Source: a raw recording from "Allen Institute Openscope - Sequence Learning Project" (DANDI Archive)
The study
Head-fixed mice on a running wheel passively watch three 2 s natural movie clips (A, B, C) while two-photon microscopy images visual cortical areas. Training sessions repeat A-B-C for 50 min, then give 20 min of random order. The project asks whether cortical neurons come to predict a learned sequence, and whether this is common to several areas.

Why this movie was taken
One excerpt of many, not chosen for its content, from the random-order part of a training session (two earlier ones on record), 62 min in. Awake male mouse 695164, Cux2-CreERT2;Camk2a-tTA;Ai93 (GCaMP6f in upper-layer excitatory neurons, brighter when a cell fires); lateromedial area (LM), one plane, 237 µm deep. Left: fluorescence. Right: dF/F against each pixel's clip median, 0 to +34%; flickering speckle is noise. 142 frames over 59.32 s, about 0.42 s apart, each averaging 4 raw frames, so fast events are blurred; motion-corrected, smoothed; 1.2 µm pixels. Onsets (s): A 14.8, 36.9, 46.9, 52.9; B 6.8, 10.8, 16.8, 18.8, 26.8, 32.9, 54.9; C 0.8, 2.8, 8.8, 20.8, 28.8, 38.9, 50.9, 58.9; grey -1.2, 4.8, 12.8, 22.8, 24.8, 30.9, 34.9, 40.9, 42.9, 44.9, 48.9, 56.9. Running speed was about 0 to 1 cm/s.

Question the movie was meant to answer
Which cells, if any, change in brightness, when, and is there any relation to the clips or grey screen?

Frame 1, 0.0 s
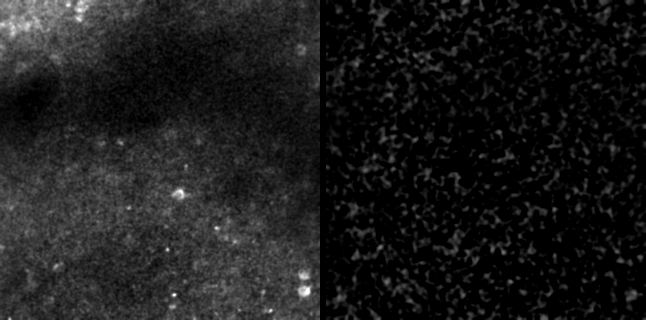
The excitatory neurons of layer 2/3 in LM, a higher visual area, receive input from V1 and combine it with local recurrent and feedback signals. When one fires, calcium enters through voltage-gated channels and binds GCaMP6f, which brightens within tens to hundreds of milliseconds and dims over roughly a second or less, so each flash reports a recent burst rather than single spikes. Upper-layer cells typically fire sparsely. The random clip order tests whether any cell follows a particular clip, the change to grey, or neither, in a mouse that is awake but almost still.

The screen has been grey for about 1.2 s, and clip C starts in 0.8 s. The population looks quiet: the dF/F side holds only scattered speckle, with no soma-sized patch standing out. A few cell bodies are visible by resting fluorescence, including one near the centre with a bright rim and a pair close together at the edge of the field. The rim fits GCaMP kept out of the nucleus; their brightness may reflect expression level as much as activity. The diffuse glow between them is neuropil, and the small bright points are probably processes cut in cross-section. The broad dark band is probably the shadow of an overlying blood vessel, where activity would be harder to detect.

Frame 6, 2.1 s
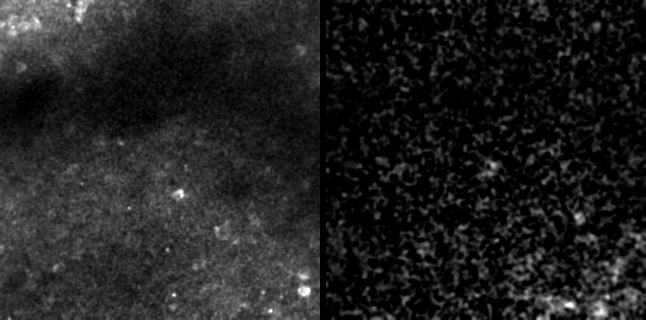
Shortly after clip C began at 0.8 s, activity became detectable in two places. About half a second into the clip, two adjacent, roughly soma-sized patches in the lower-left tissue brightened together, with a faint matching glow in raw fluorescence. By 1.7 s they had nearly faded, as expected after a brief burst; they could be two neighbouring neurons or one cell with a nearby process.

By 2.1 s, a broader rise covers the neuropil in the lower-right tissue, with a few brighter spots in it and two isolated small patches nearer the centre. Dendrites and axons active together would produce such a diffuse signal, probably reflecting shared visual or internal-state input. It has lasted only one frame, so a small focal shift remains possible. The central bright-rimmed neuron shows no clear transient, supporting the idea that its brightness is mostly baseline. One presentation cannot tie any of this to clip C.

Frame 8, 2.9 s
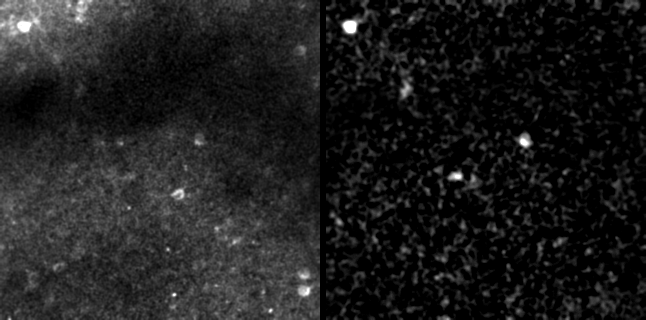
Several upper-layer neurons have just fired, each apparently alone in otherwise quiet tissue, which is the sparse pattern expected here. At 2.5 s no cell stood out; by 2.9 s a soma in the far upper-left tissue is at the top of the dF/F scale and obvious in raw fluorescence, so it probably fired a strong burst. A second cell body above the central bright-rimmed neuron also lights up, about a third above its baseline. A small patch to that neuron's left and a faint one at the edge of the vessel shadow are weaker and could be processes.

Clip C restarted at 2.8 s, directly after its first showing. Frame averaging blurs the timing, so this could be a fast response to the clip's opening or to the end of the previous showing. These cells were not noted at the first onset, which argues against a reliable onset response.

The earlier neuropil rise had gone by 2.5 s. The structures that do not change kept their sharpness across it, so a brief shared input is a likelier cause than a shift of focus.

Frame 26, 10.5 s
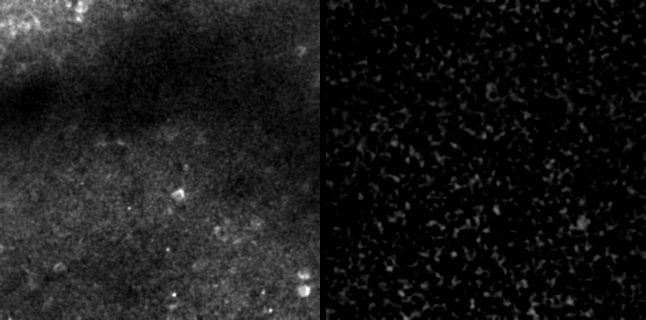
Different upper-layer neurons fire in turn, and a lower-left soma fires at about the same point in two showings of C. It rises 39% at 3.4 s, 0.6 s into C, and 20 to 25% at 9.3 and 9.7 s, 0.5 to 0.9 s into the next one, so a response to one passage of the clip is plausible. At 3.8 s, still in C, two more somata flash, one at the upper margin and one in the left tissue. The far upper-left soma fires again at 4.6 to 5.0 s, across the end of C, so it does not simply follow clip onset.

The neuron above the central bright-rimmed cell was dark by 3.4 s, then brightened from 5.9 s, 1.1 s into grey, and had doubled its fluorescence by 6.7 s, just before B at 6.8 s. A climb that starts so far ahead of B cannot be a response to it, so ongoing activity or a grey effect is likelier. Two thirds of the rise is lost by 7.2 s. Weaker patches in the left tissue and at the lower border accompany it.

At 9.3 s a thin beaded process lights up in the far upper-left tissue, probably a dendrite or axon, but the nearby soma does not visibly fire. By 10.5 s the field is nearly quiet.

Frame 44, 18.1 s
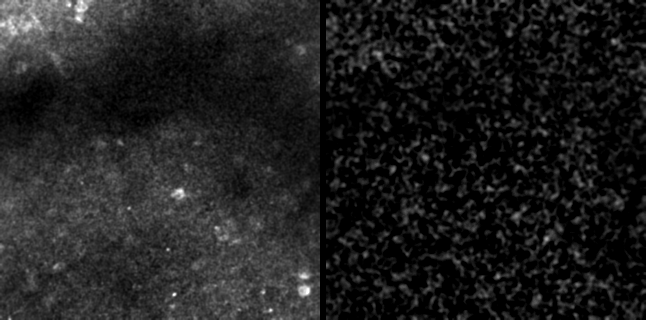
Activity stays sparse and moves from one structure to another rather than sweeping the population. At 13.0 s, 0.2 s into grey, a thin beaded process in the far upper-left tissue is active. If it is the one seen at 9.3 s during C, it follows neither clip C nor grey alone.

At 14.3 s, late in grey, a forked, smooth, tapering process at the lower-right edge is lit along both branches. It is probably a dendrite of a neuron lying beyond the field, filled with calcium by back-propagating spikes or a dendritic calcium spike. The neighbouring pair of somata did not brighten with it. A small spot in the lower-left tissue is also active.

At 15.6 s, 0.8 s into the first A, the central bright-rimmed neuron fires clearly, so although bright at rest it is not silent as it seemed earlier. It has returned to baseline by 16.8 s. A response to A is plausible, but needs the later showings to test it. At 18.1 s, during B, no cell stands out.

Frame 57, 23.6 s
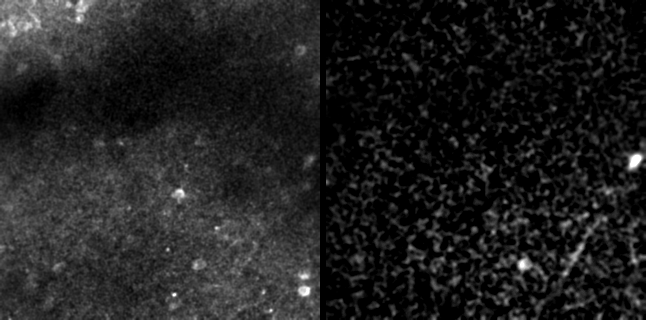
A different set of LM neurons fires at each moment, and one cell fires twice, once in B and once in C. At 19.8 s, 1 s into the repeated B, a small body in the lower-right tissue brightens, then returns to baseline by 20.2 s. At 21.0 s it fires much more strongly, over half above baseline, with several short branches lit, so it is probably a soma with its proximal dendrites. C had begun 0.2 s earlier; with 0.4 s frames a fast visual response is possible, but the B event argues against selectivity. It is silent by 21.5 s.

A left-edge soma fires at 20.2 s, late in B, and fades over the next second, so C did not drive it. The lower-left soma rises weakly at 21.5 s, 0.7 s into C, its third C showing in a row near that point.

The far upper-left process, now visibly branched, is active at 18.9, 21.0 and 21.9 s. With its earlier activity this spans B, C and grey, which argues against clip selectivity. Late in C, at 21.9 to 22.3 s, two small lower-right bodies light up.

After a quiet field at 22.7 s, a soma at the right edge and a ring-like one in the lower-right tissue fire at 23.6 s, 0.8 s into grey. A straight process lit with them points toward the edge soma and may be its dendrite. A response to C ending is possible, but this is one instance.

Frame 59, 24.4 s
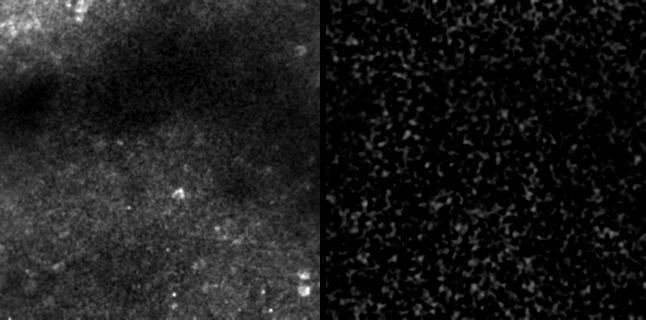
The activity seen early in the grey period has ended, and its parts faded at different times. At 24.0 s, 1.2 s into grey, the edge soma is still at the top of the dF/F scale, while the ring-like soma has nearly faded and the straight process is gone. Thin dendrites usually clear calcium faster than a soma because of their high surface-to-volume ratio, so the process could still belong to the edge cell, but nothing here connects them. Two weaker patches appear in that frame, one between the edge soma and the process's former position and one in the left tissue; both could be out-of-focus somata or neuropil.

By 24.4 s, still in grey, no structure stands out. The edge soma falls from nearly 50% above baseline to under 10% within one frame, which GCaMP6f can do once spiking stops; the neuron above the central cell dropped almost as fast after 6.7 s. Structures that do not change stay equally sharp, so movement in depth is not needed to explain the end of this activity. The firing at 23.6 s therefore looks real, but one instance cannot show a response to C ending.

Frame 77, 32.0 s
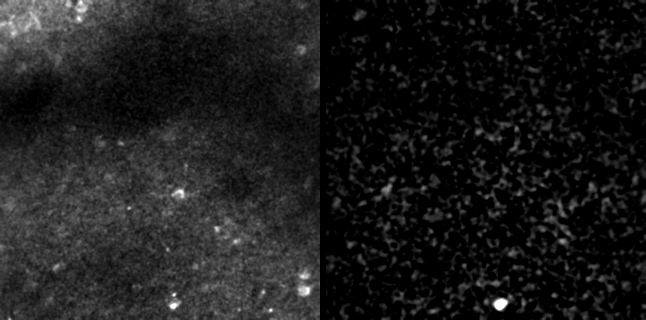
A neuron at the lower border becomes active in grey, first weakly and then strongly, while another set of cells fires as C opens. From 25.2 to 26.5 s, in the second grey period in a row, the lower-border soma is about a fifth to a quarter above baseline; it is dark at 26.9 s, just after B begins. It rises again at 31.1 s, 0.2 s into the next grey, and by 32.0 s its compact soma is at the top of the dF/F scale and bright in raw fluorescence, while the central neuron and edge pair look unchanged. This fits a real burst and a possible grey effect, though it was silent in the earlier grey periods.

At 29.0 s, 0.2 s into C, three structures light together: a lower-left soma, the branched lower-right cell that fired at the same point in C at 21.0 s, and the far upper-left process. Shared drive from the clip's opening is possible, but the lower-right cell and the process have also fired in B. At 29.4 s, 0.6 s into C, the other lower-left soma rises weakly, as in the three previous showings, with a patch near it. The branched cell fires again at 30.7 s, late in C, and is silent by 32.0 s.

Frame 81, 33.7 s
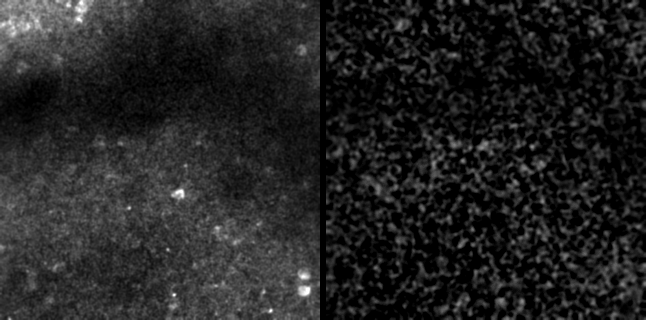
The lower-border neuron kept firing through the rest of the grey period, then fell silent around the start of B. Its soma stays at the top of the dF/F scale at 32.4 s and looks slightly larger and brighter in raw fluorescence at 32.8 s. GCaMP6f would normally be dimming by then after a single brief burst, so further spikes probably renewed the calcium, though the clipped scale hides the true peak. The patch shrinks at 33.2 s, 0.3 s into B, and is gone by 33.7 s, leaving only a faint cell body. A bright point just above it, probably a separate process, stays steady, which again argues against a focal shift.

Because firing was already under way in grey, B did not trigger it. B could have suppressed the cell by recruiting inhibition, but a burst that simply ended fits equally well. No other soma stands out in B's first 0.8 s, consistent with no reliable onset response among the visible cells.

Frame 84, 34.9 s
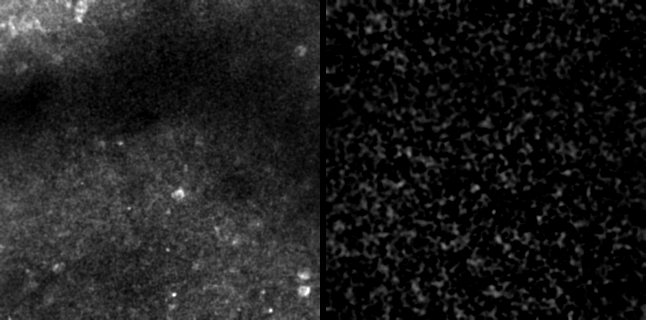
Activity late in clip B is again brief and local, with different structures active in turn. At 34.1 s, 1.2 s into B, the far upper-left process lights up as a thin beaded line. By 34.5 s it is mostly dim, with a brighter spot left at its inner end, perhaps a swelling that clears calcium more slowly. If it is the same process as before, it has now been active at differing times within B, as well as in C and grey, so ongoing firing of its parent neuron fits better than a clip response.

At 34.5 s a small body in the lower-right tissue brightens, with a faint counterpart in raw fluorescence; a weaker patch near the lower border accompanies it. Both are gone by 34.9 s. Such a short event suggests a few spikes or a thin process, though one frame cannot exclude slight movement. The lower-border neuron stays silent through the rest of B. Grey is only just starting, too recently to show a response.

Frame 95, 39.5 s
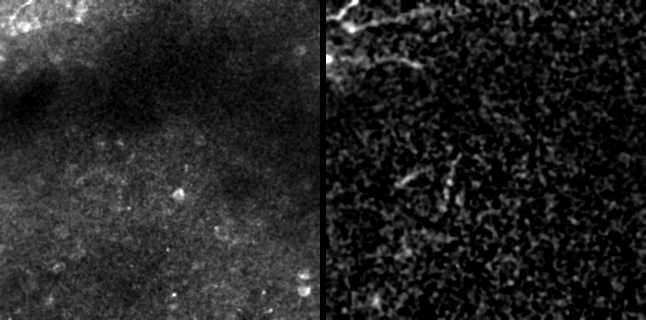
The lower-border neuron has fired again in grey, the third such period running. Its soma climbs from 35.8 s, reaches the top of the dF/F scale at 36.6 s, stays there at 37.0 s, just as A begins, and is dark by 37.4 s. The repetition makes a grey preference more plausible, but the cell was silent in earlier grey periods, so the case is unproven. A soma beside the vessel shadow is also active, from 35.8 to 36.6 s.

During the first second of A, from 37.0 to 37.9 s, a small patch below the vessel shadow stays raised by about a fifth, a candidate A response. The central bright-rimmed neuron shows no clear transient, weakening a reliable A response in that cell.

At 38.7 s, late in A, the far upper-left soma brightens weakly. By 39.5 s, 0.6 s into C, long processes run from this spot and nearby, and two more appear left of the central neuron. Spikes spreading calcium through dendrites could explain this, and static structures stay sharp, so movement in depth is not indicated. The two lower-left sites also rise weakly at 39.1 to 39.5 s; one of them has now done so in five consecutive showings of C.

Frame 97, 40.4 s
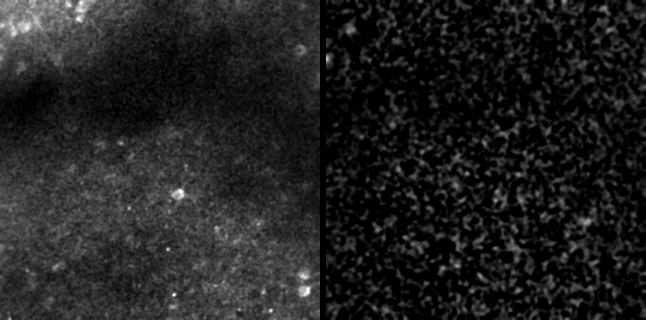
The processes that lit early in clip C have gone silent together, leaving one active body behind. By 40.0 s, 1.1 s into C, the far upper-left processes and the two left of the central neuron have all vanished within one frame, while a compact spot at the left edge, where a curved process began at 39.5 s, stays bright. It is faint by 40.4 s, a decline that fits GCaMP6f clearing after a burst in a soma cut by the field's edge. The curved process may be its dendrite, clearing calcium sooner than the thicker body.

Thin processes in separate places disappearing at once suggests a brief event shared by several cells, each losing dendritic calcium within 0.4 s. A shift of focus would also do this, but the unchanging somata and fine points are as sharp at 39.5 s as afterwards, so real activity is the better reading. With C still playing and no other cell clearly active, nothing here shows a sustained response to it.

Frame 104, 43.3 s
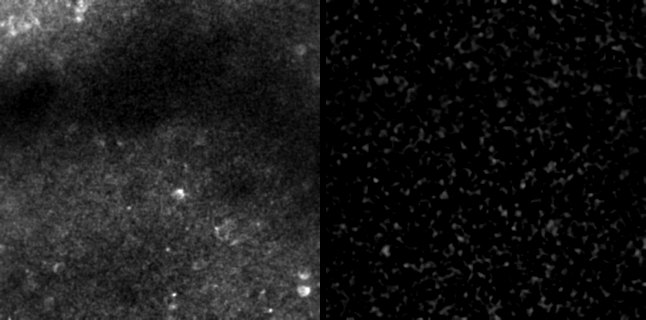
The far upper-left neuron fires a strong burst as clip C ends. Its soma was only faintly raised at 40.4 s. By 40.8 s it is at the top of the dF/F scale, with a process leading from it, and at 41.2 s the process has mostly faded while the soma stays bright. This supports calcium clearing sooner from dendrites, and suggests that at least some of the nearby processes belong to this cell.

The forked process at the lower-right edge also lights at 40.8 s and is gone by 41.2 s. It has the same shape and place as the one active late in grey at 14.3 s, so its activity is not confined to one stimulus.

The lower-border neuron jumps to about 70% above baseline by 41.2 s, 0.3 s into grey, then decays until 42.9 s. It has now fired in each of the last four stretches of grey, sometimes from the start and sometimes building later, which favours a general grey bias over a late-grey preference. A small body left of the central neuron, active once before at 2.9 s, brightens at 41.6 s and is fading at 42.1 s. By 43.3 s, with grey continuing, the field is quiet.

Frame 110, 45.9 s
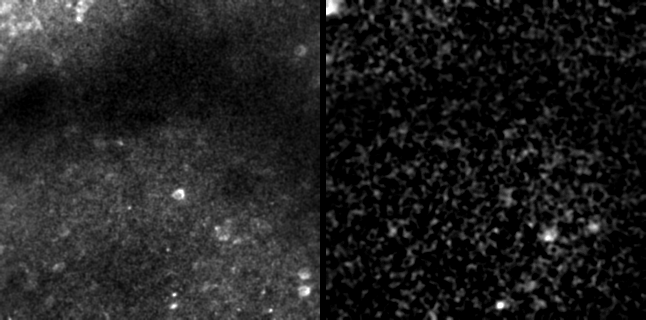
The screen has now been continuously grey for about 5 s, so the activity resuming here has no clip change to drive it and probably reflects ongoing network firing. The lower-border neuron begins brightening at 43.8 s, holds about a third above baseline at 44.2 to 44.6 s, climbs to about 80% by 45.0 s, with clear brightening in raw fluorescence, and is dimming by 45.9 s. This rise over about a second suggests repeated spikes. It is this cell's fifth clear burst beginning in grey, which strengthens a grey bias, but this one starts about 3 s after C ended, which argues against an offset response.

Other structures follow in turn: a soma-sized patch in the right tissue at 44.2 to 44.6 s, then, from 45.0 s, a left-edge spot and a process in the far upper-left, where a compact corner body is bright by 45.9 s. A ring-like lower-right soma, lying above the one that fired at 23.6 s, and a smaller neighbour also brighten at 45.9 s. Other somata nearby keep their brightness and sharpness, so this pair was probably firing.

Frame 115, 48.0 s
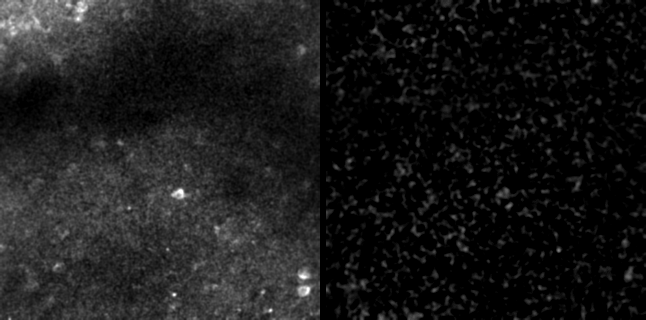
The lower-border neuron's long grey-period burst ends just before A, so the clip cannot have stopped it. Its soma, already down to about half its peak at 45.9 s, holds there at 46.3 s and is at background by 46.7 s, ahead of A's onset at 46.9 s. Further spikes probably held calcium up between those first two frames, and firing then ceased while the screen was still grey. The bursts that stopped near the B at 32.9 s and the A at 36.9 s may likewise have ended on their own, which weakens the idea of inhibition by clips.

The upper-left corner body and the ring-like lower-right soma also fade by 46.7 s. A weak patch in the upper-left tissue then appears, more compact at 47.1 s, so it probably began before A could drive it. A small patch below the vessel shadow flashes at 47.5 s, 0.6 s into A; the same place was active through the first second of the previous A, so a weak, variable A response is plausible there. The central neuron shows no clear transient, as in the previous A. By 48.0 s the visible cells are quiet.

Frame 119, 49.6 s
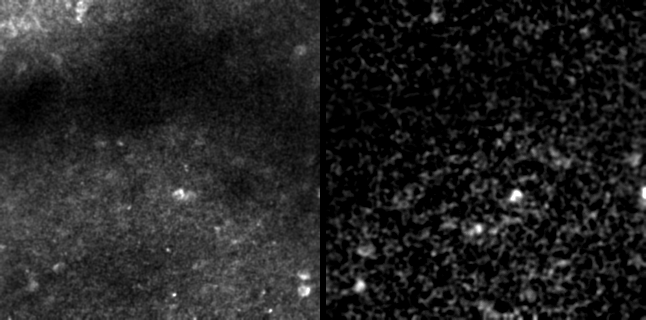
Several LM structures brighten together early in grey, possibly after clip A's end. The field stays mostly quiet through late A, with two weak patches at 48.8 s, one near the vessel shadow and one in the left tissue, gone by 49.2 s. A body at the right edge begins brightening at 49.2 s, 0.3 s into grey, and is a third above baseline by 49.6 s. It lies about 40 µm below the edge soma that fired at 23.6 s, so it is a different cell; that soma rises weakly too.

By 49.6 s a compact body touching the central bright-rimmed neuron is at the top of the dF/F scale and newly visible in raw fluorescence, so this is probably a neighbour or process rather than that neuron firing. Spots to its lower left and two in the lower-left tissue join it, with a slight neuropil rise. These lower-left spots lie apart from the soma that has followed C. Shared input, or a response to A ending, could drive all this at once. Unchanging somata and fine points keep their sharpness and brightness, which argues against movement in depth. The lower-border neuron shows no burst yet.

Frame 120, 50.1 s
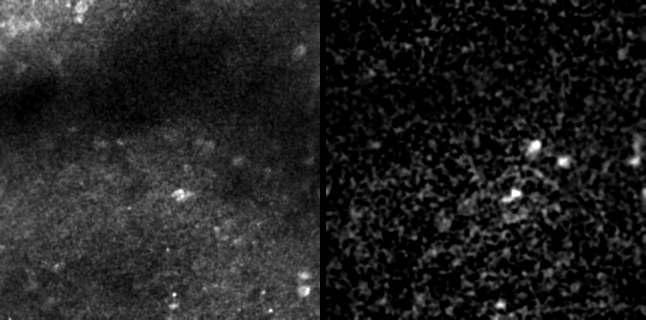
Several neurons are active late in this grey period, taking over from one another rather than firing as a single volley. At 50.1 s, 1.2 s into grey and 0.8 s before C, two soma-sized bodies above and to the right of the central bright-rimmed neuron reach or approach the top of the dF/F scale, with matching new brightness in raw fluorescence. The nearer lies just beside the cell that fired at 6.7 s, which itself stays near baseline, so it is probably a neighbour.

The lower-border neuron also brightens, by about 30%, below its steady neighbouring point. This begins its sixth burst in grey, adding to that cell's apparent bias.

The body touching the central neuron stays bright and gains a short extension, perhaps a process. The right-edge body dims, while the soma above it strengthens; spots in the left tissue have gone. Because the edge pair and other static structures look unchanged, real firing probably explains the new somata.

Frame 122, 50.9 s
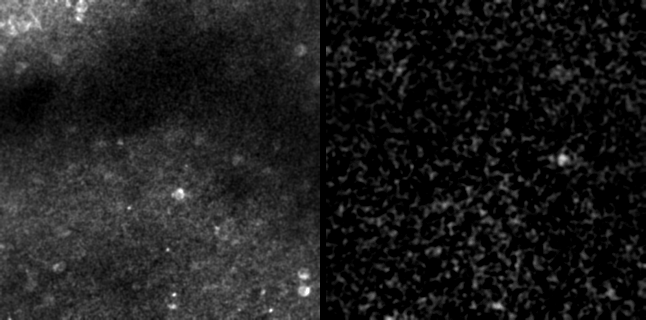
The grey-period activity breaks up as clip C begins, and the lower-border neuron again stops near a clip onset. It strengthens at 50.5 s, late in grey, to about 40% above baseline, then falls by more than half in the frame at C's onset, 50.9 s. Calcium must already have been clearing by then, so firing probably ceased before C could act, as it did ahead of the A at 46.9 s. Active suppression by clips is therefore not needed to explain these stops.

The soma above the central neuron dims at 50.5 s while a patch appears beside it, and both are gone by 50.9 s, as is the body touching the central neuron. The soma to the right drops to near baseline at 50.5 s and returns, weaker, at 50.9 s. Two brief bursts 0.8 s apart would do this, since GCaMP6f can lose most of a small signal within one frame. Static structures show no change of focus across these frames, so the switching is probably a rapid turnover of active cells. It is too soon for a response to C.

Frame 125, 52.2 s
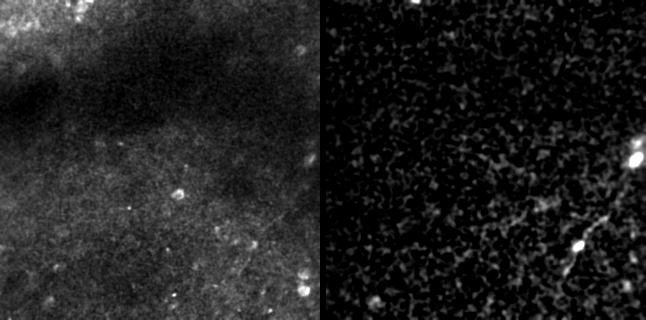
A lower-left neuron fires its strongest burst yet, at the point in clip C where it usually fires. At 51.3 s, about 0.4 s into C, its soma is some 70% above baseline and bright in raw fluorescence; it stays there at 51.7 s and is faint by 52.2 s. The same soma rose 0.5 to 0.9 s into the previous five showings of C, missing only the first, and never in A, B or grey, so it very probably responds to an early passage of C, with a strength that varies from showing to showing. A second lower-left site and one at the upper margin join it, as at 1.3 s, with a neuropil rise around them that is gone by 51.7 s.

By 52.2 s, 1.3 s into C, the right-edge soma fires, and a process pointing toward it lights with a bright body along its length. The process follows the same course as at 23.6 s, in grey, so this pairing is not tied to C's offset and a shared dendrite gains support. The body is the small one active at 22.3 and 30.3 s, each late in C; it could be a swelling of that dendrite or a separate cell, and not the branched cell of 21.0 s. The lower-border neuron stays silent.

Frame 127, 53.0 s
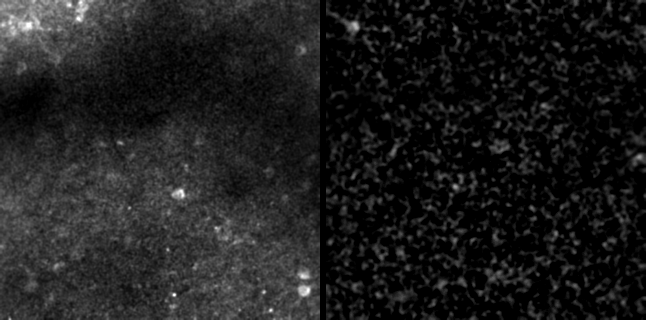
The right-edge neuron's burst ends as clip C gives way to A, with its putative dendrite falling silent first. At 52.6 s, 1.7 s into C, the process has vanished and the bright body along it is almost dark, while the edge soma stays at the top of the dF/F scale and the patch above it dims. By 53.0 s the soma is faint. The same order followed the 23.6 s event, in grey, so it fits one neuron whose thin dendrite clears calcium sooner than its soma.

The body on the process lost about four fifths of its rise within one frame, which suits a dendritic swelling but is also possible for a small soma once spiking stops. Weak patches at the lower border and near the edge pair disappeared with it. Static structures keep their sharpness, so they probably stopped firing rather than left the focal plane.

A weak patch in the far upper-left tissue appears at 53.0 s, only 0.1 s into A and probably too early to be driven by it. Otherwise the visible cells are quiet.

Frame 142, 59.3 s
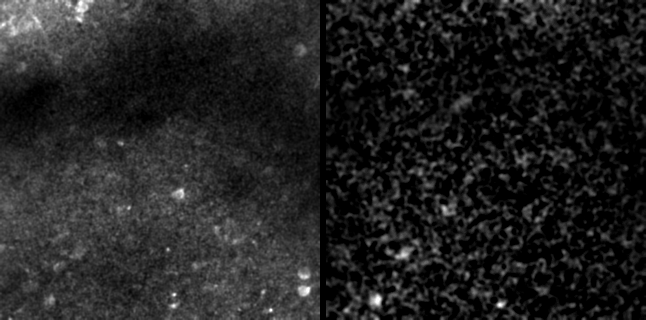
The lower-left neuron fires early in clip C again, its seventh response in eight showings, after two more grey-period bursts in the lower-border neuron. A patch beside the edge pair brightens at 53.9 s, late in the first second of A, and the field looks quiet at 55.1 and 56.4 s during B. The branched lower-right cell rises weakly at 56.8 s as B ends. At 57.2 s, 0.3 s into grey, the lower-border soma and thick branched processes in the far upper-left tissue light up strongly; the soma is dark by 57.6 s, while the processes fade over the next second. At 58.9 s, just as C begins, both are bright again. The soma had already begun to rise at 58.5 s, so this burst started in grey and was not evoked by C.

At 59.3 s, 0.4 s into C, the lower-left soma is up by about 30%, with its usual partner site, a patch left of the central neuron and a diffuse neuropil rise. This fits a true response to an early passage of C. The lower-border neuron is already declining, consistent with a burst that began before the clip. Its bias to grey holds for eight bursts, but one minute cannot show whether grey itself drives it.

